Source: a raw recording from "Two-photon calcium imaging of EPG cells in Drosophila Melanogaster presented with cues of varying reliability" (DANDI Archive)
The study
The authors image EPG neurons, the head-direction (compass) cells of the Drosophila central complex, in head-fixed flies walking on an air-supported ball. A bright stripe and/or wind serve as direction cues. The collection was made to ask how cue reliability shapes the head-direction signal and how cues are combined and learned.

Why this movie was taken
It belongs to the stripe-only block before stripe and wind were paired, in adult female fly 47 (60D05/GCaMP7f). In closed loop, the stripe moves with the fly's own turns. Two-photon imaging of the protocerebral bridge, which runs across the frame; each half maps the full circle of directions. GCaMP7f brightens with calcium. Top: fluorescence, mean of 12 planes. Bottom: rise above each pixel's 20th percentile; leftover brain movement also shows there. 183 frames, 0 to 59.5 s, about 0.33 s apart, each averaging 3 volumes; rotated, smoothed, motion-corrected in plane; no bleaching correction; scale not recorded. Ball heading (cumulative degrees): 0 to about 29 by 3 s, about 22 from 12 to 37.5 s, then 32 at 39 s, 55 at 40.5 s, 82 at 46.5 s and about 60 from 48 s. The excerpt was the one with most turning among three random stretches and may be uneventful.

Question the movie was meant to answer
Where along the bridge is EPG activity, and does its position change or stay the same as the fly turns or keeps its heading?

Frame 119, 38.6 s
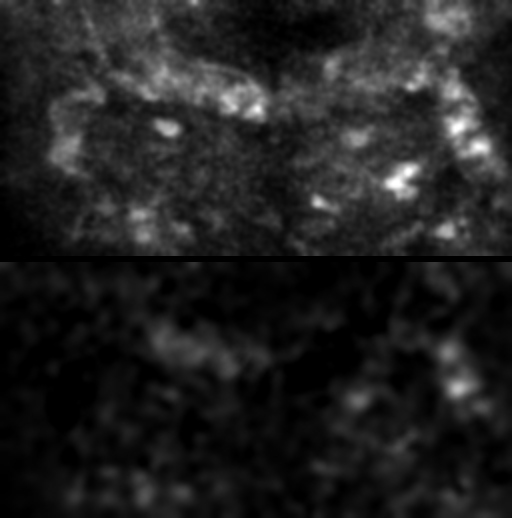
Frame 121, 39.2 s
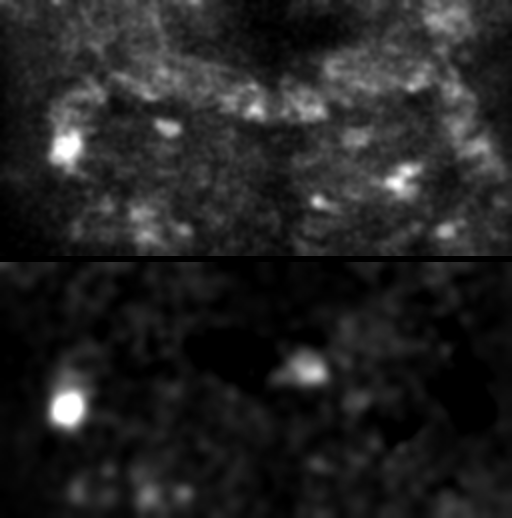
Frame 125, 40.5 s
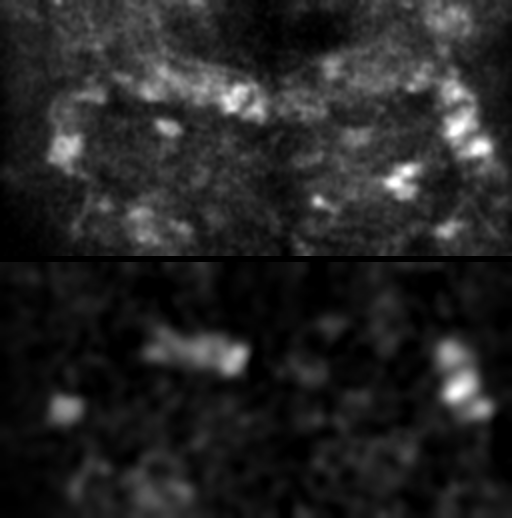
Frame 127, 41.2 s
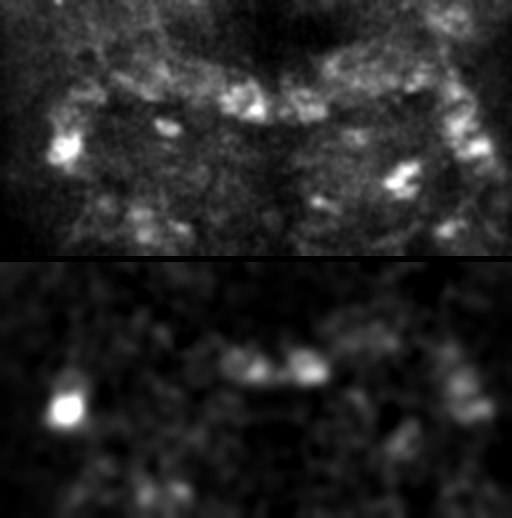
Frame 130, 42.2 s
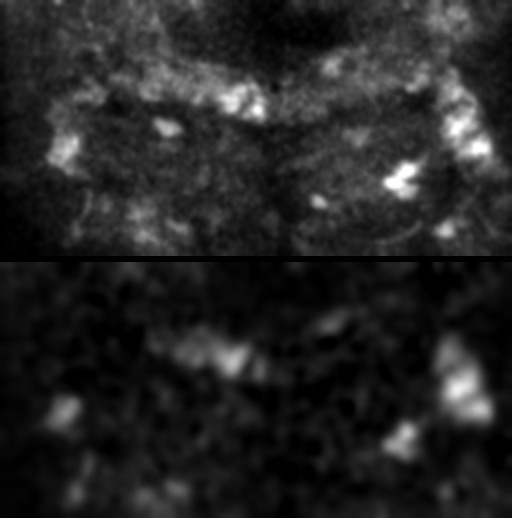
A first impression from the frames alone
EPG activity is exchanged between two headings instead of sliding between them. Seen: the bump is at the advanced pair at 38.6 s, back at the old pair by 39.2 s, at the advanced pair at 40.5 s, with the old pair strong again at 41.2 s, and back at the advanced pair by 42.5 s. Activity is spread over both at 43.5-44.1 s, and the advanced pair wins at 45.8 s. Some steps take about one frame, and both pairs glow together at 41.2 and 43.5 s. Both halves change as matched copies, while most structures outside the bridge stay put. Known: ring-attractor models allow both drifting and jumping bumps, depending on the strength and width of input. Inference: two inputs, for example turn-driven PEN activity and a stripe-bound or older heading, may compete, with broad inhibition picking one. Brief real turns between the 1.5 s ball samples could produce some steps. Averaging three volumes could also make a fast slide look like two simultaneous bumps.

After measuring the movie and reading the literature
Fly compass bump swings back and forth
In one fly, during one burst of turns, the compass signal swung several times between neighbouring directions, roughly in step with the ball; whether it slid along with unrecorded turns or briefly held two directions at once cannot be settled from this clip.

The deciding tests could not be run: single volumes, separate planes and full-rate yaw are not in this clip. One test I could run went against my first reading: a single bump of realistic width, shuttled faster than the sampling, does not give the dip seen at L1 (predicted about .8-.9 of the peak, observed .46).

What is seen is one event in one fly. It is nearly still until 37.5 s, then turns in a burst, and its compass activity swings between glomeruli L8/R1 and L2-L4/R5-R7. It is advanced at frames 118-119, at L8/R1 at 120-124, advanced at 125, back by 127, advanced at 130-133, spread at 134-140, advanced from 141. The two halves change together (r .77). In-plane shift is 0.2 px or less, but background reaches 1.25 times its quiet level and depth motion is untested.

The two sites are not far apart. The outer tip of one half neighbours the inner glomerulus on the ring, so they lie about 95-130 deg apart. Some transitions slide through L1/R8 (frames 127-131; also 6-8). Two single-frame steps exceed 60 deg, both 70 deg with weak vectors. Averaging three volumes and twelve planes, and a percentile baseline that absorbs lasting activity, could make a broad or fast bump look double. Scaled to each glomerulus's range, 134-139 is nearly flat; in dF over minimum a dip remains.

The bump is tied to the ball: slope -1.95, r -.93 outside the burst, and r about -.8 in it, best near zero lag. The fastest step needs about 110 deg/s of yaw, unremarkable. I therefore infer undersampled real turns at about 55%. Against this, 7 of 7 samples from 39.0 to 48.0 s place the bump 18-59 deg toward the old site, one return turn is unrecorded, and the slope near 2 is unexplained. A broad bump (20%) or brief two-site exchange (20%) remain open. Competing inputs and inhibition are untested.

Elsewhere, 3 of 5 movies show repeated reversals, 1 of 5 a comparable step, and 0 of 5 a six-frame broad bright state, though 2 of 5 have shorter ones. The bump follows the ball poorly in both wind movies.

The source describes smooth tracking and discards poor single-bump fits. The nearest paper opened, PMC5306390, describes sliding, jumping and switching between two identical stripes. Only coexistence under one stripe would be new, and it is not shown.

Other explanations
1. Brief two-site exchange or coexistence (about 20%). For: 124-125 changes within one frame, L1 only 10-28% of range at 125-126 is hard to read as a slide; raw dip at L1/R8 in 134-139; bump held toward the old site in 7 of 7 samples. Against: adjacent transitions slide; step speeds ordinary; single frames average three volumes; baseline exaggerates gaps; one bright stripe, no second cue. Competing PEN or stripe inputs and broad inhibition were not measured at all.
2. Broad, weak-vector bump during turning, with or without offset drift (about 20%). For: strength .18-.29 at 134-139 while bridge dF/F is .45 versus .27 at rest; R2-R4 above the mixture (R3 z 5.0, R4 z 7.9); near-flat range-normalised profile. Short broad, bright runs in 2 of 5 other movies. Against: raw dip at L1 and L5-L6.
3. Artefact only (about 5%). For: three-volume averaging, 12-plane mean, baseline, background change to 1.25x. Against: both halves alternate in the raw panel; L8/R1 rises again at 127 and 134, which GCaMP decay cannot do.

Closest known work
Nearest, opened: PMC5306390 (Kakaria & de Bivort), a model that also relates Seelig & Jayaraman 2015: bump slides or jumps, and switches now and then between two identical stripes. Same: alternation between sites. Different: two competitors there, one stripe here.
PMC9286743, opened: model moving from smooth shifts to jumps at about 90 deg, new bump appearing before the old vanishes, said to match Kim et al. 2017; driven by strong imposed stimulation with no head movement.
PMC7419142, opened: model; fly circuit jumps, locust circuit moves gradually after sudden cue change.
PMC5440168, opened: EPG bumps in both bridge halves move with turns; speculates that lower bump amplitude destabilises the compass when PEN output is impaired.
PMC12321575 (source), opened: tracking and bump width.
PMC9584540, PMC11365315, PMC13450861: not opened, search summaries only. Seelig & Jayaraman 2015 and Kim et al. 2017 were not found by my searches.
Left as new: at most coexistence under one stripe in natural turning, not established.

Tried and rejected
Pixel-based, range-normalised vector average gave 7 steps above 90 deg and runaway unwrapping, inflated by never-active glomeruli; replaced by glomerular dF over minimum. The 10th-percentile baseline makes L1 and L2 go negative. A uniform rise lowers chi2/17 at 134-139 only from 9.7 to 7.9. First shuttling simulation used an over-narrow bump; repeated with realistic widths in a check, where it failed to give the L1 dip. In 15981965, 8 pixel-estimate steps above 60 deg all occur at vector strength .2 or less.

